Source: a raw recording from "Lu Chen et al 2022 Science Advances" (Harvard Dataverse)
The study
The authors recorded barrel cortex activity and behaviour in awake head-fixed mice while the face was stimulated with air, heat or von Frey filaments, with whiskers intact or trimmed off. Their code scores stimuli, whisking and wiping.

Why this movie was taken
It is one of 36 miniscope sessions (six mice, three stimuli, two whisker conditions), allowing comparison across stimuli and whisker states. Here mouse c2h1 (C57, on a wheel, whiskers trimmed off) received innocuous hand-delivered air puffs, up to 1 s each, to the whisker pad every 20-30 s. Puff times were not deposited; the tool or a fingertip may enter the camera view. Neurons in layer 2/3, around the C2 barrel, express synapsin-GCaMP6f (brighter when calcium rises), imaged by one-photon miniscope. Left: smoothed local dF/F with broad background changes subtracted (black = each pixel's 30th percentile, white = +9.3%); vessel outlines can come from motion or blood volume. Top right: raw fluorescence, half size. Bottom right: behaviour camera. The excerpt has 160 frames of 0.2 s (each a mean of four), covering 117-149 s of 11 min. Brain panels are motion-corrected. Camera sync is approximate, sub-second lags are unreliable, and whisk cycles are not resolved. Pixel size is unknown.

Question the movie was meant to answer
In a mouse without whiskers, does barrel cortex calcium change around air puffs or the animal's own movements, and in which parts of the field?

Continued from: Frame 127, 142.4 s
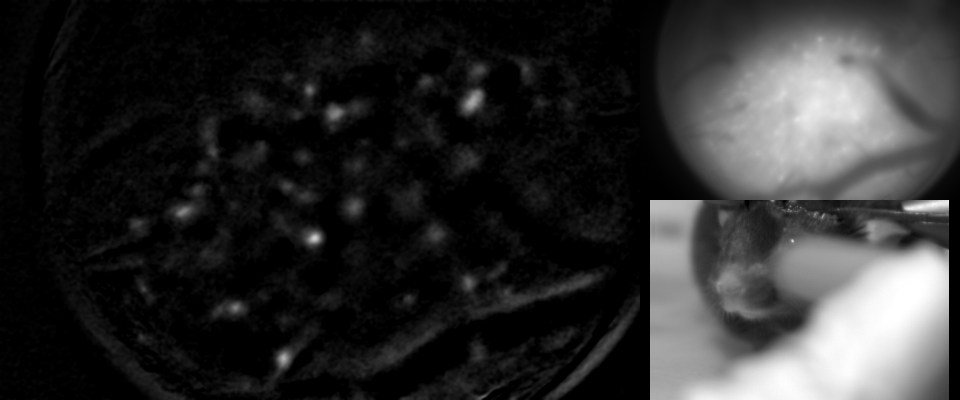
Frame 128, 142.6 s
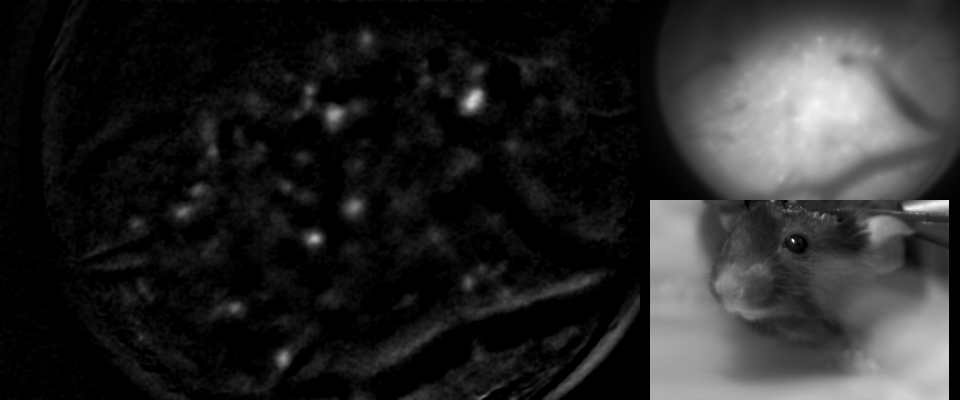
The blink is over and the mouse is starting to walk, while the cortex still shows a thinned set of neurons rather than a broad surge, with about 13 of 170 sites active. As the hand drops away, the eye is fully open with a crisp corneal glint, confirming the reopening suspected at 142.4 s. A closure of under about a second fits a trigeminal or startle blink. No paw is at the face. The trunk bulge behind the head has shrunk, and a blurred foot now lies ahead of the spot where one stayed planted before the hand came, so stepping has probably begun.

The upper vessel-side neuron stays brightest and the upper-central neuron holds its rise, so both are probably still spiking. A cell at the upper edge and the upper member of a left-side pair brighten modestly. The earlier central neuron dims slightly while its neighbour holds, and several vessel-side and lower cells fade. Lingering touch, air offset or movement could support the small risers, as could spontaneous turnover. Vessel and rim outlines remain strong, so residual brain displacement could account for some of the dimming.

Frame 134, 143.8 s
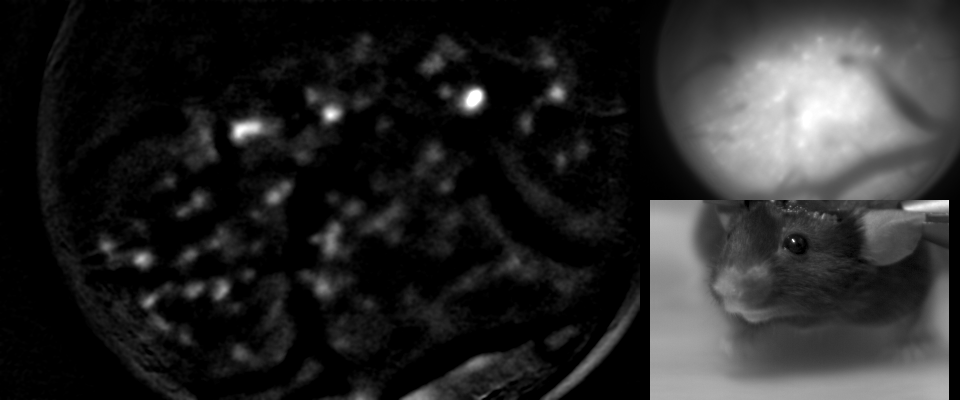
The cortex now recruits a broad, uneven ensemble while the mouse runs, repeating the sequence of the first encounter. Active sites climb from about 13 of 170 at 142.8 s to 35 at 143.8 s, and raw fluorescence brightens over most of the field, by roughly 4-8%, least around the vessels. The upper vessel-side neuron brightens further. Lower-left cells gather from 143.0 s, and an elongated upper-left source, perhaps adjacent neurons, is faint at 143.0 s but strong by 143.4-143.8 s. A far vessel-side cell joins by 143.4 s. The two central neurons prominent at 142.6 s fade as diffuse patches form around them.

The hand has almost gone by 142.8 s. A foot slides under the body, the trunk swings widely at 143.0 s, a limb is lifted at 143.2 s and a foot is down again by 143.6 s, with the eye open and no wipe. Locomotion and arousal could raise excitability through neuromodulatory and motor-related input; delayed touch effects and startle remain possible. The lower-vessel outline vanishes and new dark vessel-like bands appear from 143.4 s, so brain displacement or blood volume probably contributes to the diffuse patches, less plausibly to the compact, steadily rising cells.

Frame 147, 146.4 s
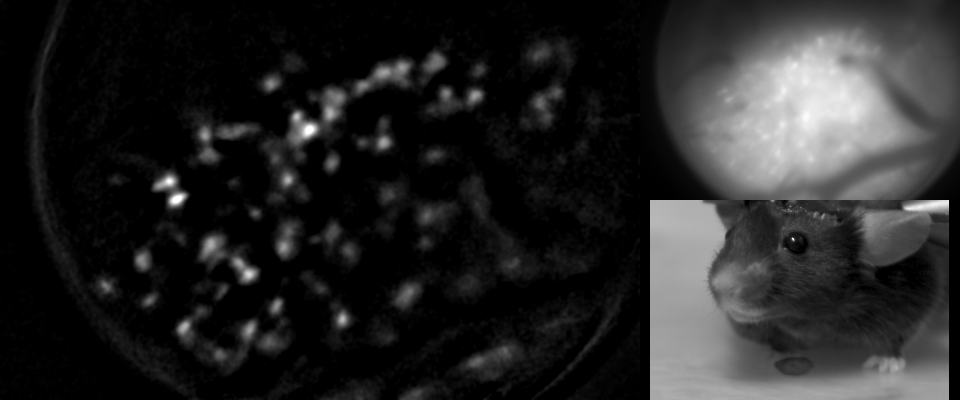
The cortex sustains and broadens its activity during running: about 45 of 170 sites are active from 144.2 s, mostly in the left half and upper-central band, while the lower vessel-side part stays weak. Membership still changes. The upper vessel-side neuron fades from 144.6 s and the elongated upper-left source dims, but a left-edge cell surges by 144.6 s and gains a bright neighbour by 146.4 s, and a central neuron climbs from 145.2 s onward. Raw fluorescence peaks near 144.8 s, 10-14% above its usual level away from the vessels, so diffuse calcium probably rises as well.

The steps now form a bout of more than three seconds. Body and limbs stay blurred through 145.2 s, a dark mark on the wheel slides backward from ahead of the mouse to beneath its chin between 145.4 and 146.2 s, and a foot is sharply planted by 146.4 s, with no hand, blink or wipe. Other work finds such increases at running onset lasting several seconds without touch (PMC6565743). Locomotion-linked arousal and motor-related input therefore probably favour this recruitment more than direct air or touch, though delayed effects remain possible. Cells gain contrast in raw fluorescence while vessel edges do not sharpen, so calcium explains the change better than a focus shift.

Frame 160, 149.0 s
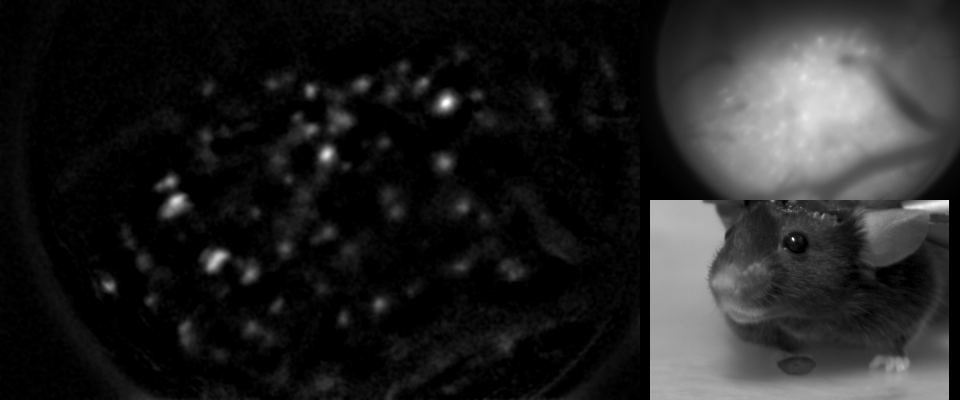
The broad ensemble winds down after the mouse stops running, but only partly: active sites hold near 50 of 170 until 147.0 s, then fall to about 29 by 149.0 s, still about twice the number before the run. The bright central neuron and the elongated upper-left source fade first, and most of the upper-central band and lower-left group follow, consistent with slower spiking and calcium clearance. Other cells rise against this decline: a lower-left neuron strengthens to about 148.2 s, an upper vessel-side one climbs from 147.2 s to a peak near 148.2 s, and a central one emerges by 147.6 s and peaks near 148.6 s. The left-edge cell stays bright before dimming, so it probably kept spiking.

The foot stays planted and the eye open, with no hand or wipe. Recruitment outlasts the last step by about a second before shrinking, which fits arousal or locomotor drive fading slowly, and GCaMP6f adds some lag. Raw fluorescence falls with it, by about 8-10% in the neuron-rich areas since 146.4 s, without a change in vessel sharpness beyond the dimming, so a focus shift explains the fade poorly. The widest recruitment in this excerpt accompanied its two running bouts, near 123 and 144-147 s, rather than the hand's approach.

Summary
Layer 2/3 neurons of barrel cortex fire sparsely, and GCaMP6f reports that spiking as calcium transients. Thalamic and layer 4 input, recurrent excitation, inhibition and arousal are known to shape it. Here small sets of neurons were active throughout and kept handing over to others, with about 11-24 of 170 bright sites active at most quiet moments. Twice the hand brought its tip to the face, and twice the same sequence followed. In the first, the trunk began to twist at 120.8 s, the mouse blinked at 121.2 s, and it ran briefly until about 123.2 s while active sites rose from 15 (120.2 s) to 42 (123.4 s). In the second, the lids closed at 142.0-142.2 s, stepping began by about 142.6 s, and active sites rose from 13 (142.8 s) to about 50 (147.0 s), falling to 29 by 149.0 s. In between, with the tip parked at the edge of view, single cells fired strongly (125.5-132.1 s), and a moderate upper-central ensemble formed at 133.3 s just after the pad moved.

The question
The movie answers this partly. Calcium changed around both encounters. As the tip approached, only scattered cells changed, some before any facial reaction, and similar turnover occurred without an approach. The clear change came with and after the reactions: broad recruitment across the left half and upper-central band during both runs, while the lower vessel-side field stayed weak. Raw fluorescence also brightened diffusely by roughly 10% around both runs, a shared change the local signal subtracts; it was rising by the first blink but hardly by the second. Both runs followed the hand directly, so movement, startle and delayed touch cannot be separated. In another trimmed mouse of the same experiment (c2h4), recruitment followed the first encounter after a blink and a flinch without stepping, so running may not be required. No airflow was visible, puff times are missing, sync is loose, and brain motion or blood volume may add to the diffuse part. Neither a puff response nor its absence is established.

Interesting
1. Adjacent neurons alternated: in one bright pair, dominance passed from one cell to the other between 126.1 and 129.5 s. They may receive different inputs or inhibit each other through interneurons. I am fairly sure of separate time courses, unsure of mechanism. Two-photon imaging with pairwise correlations, then silencing interneurons, would test this.

2. Movement size and ensemble size went together: runs gave the widest recruitment, and between encounters brief pad movements were followed about 0.4 s later by more new cells (correlation 0.53; at most 0.22 when one trace was shifted in time). Arousal may set ensemble size, with movement as its sign; cholinergic and noradrenergic axons track both (PMC10238096). Confidence is moderate for the association, low for the cause and exact lag. Pupil and wheel recordings, a calcium-independent fluorophore, and blocking those inputs would test it.

3. The second blink (142.0-142.2 s) came before any broad cortical rise, fitting a brainstem reflex that need not involve barrel cortex. The first (121.2 s) came as diffuse fluorescence was already rising, so the order is uncertain. I am confident of both blinks, less so of the independence. Timed puffs, eyelid recording and cortical silencing would show whether blinks persist.

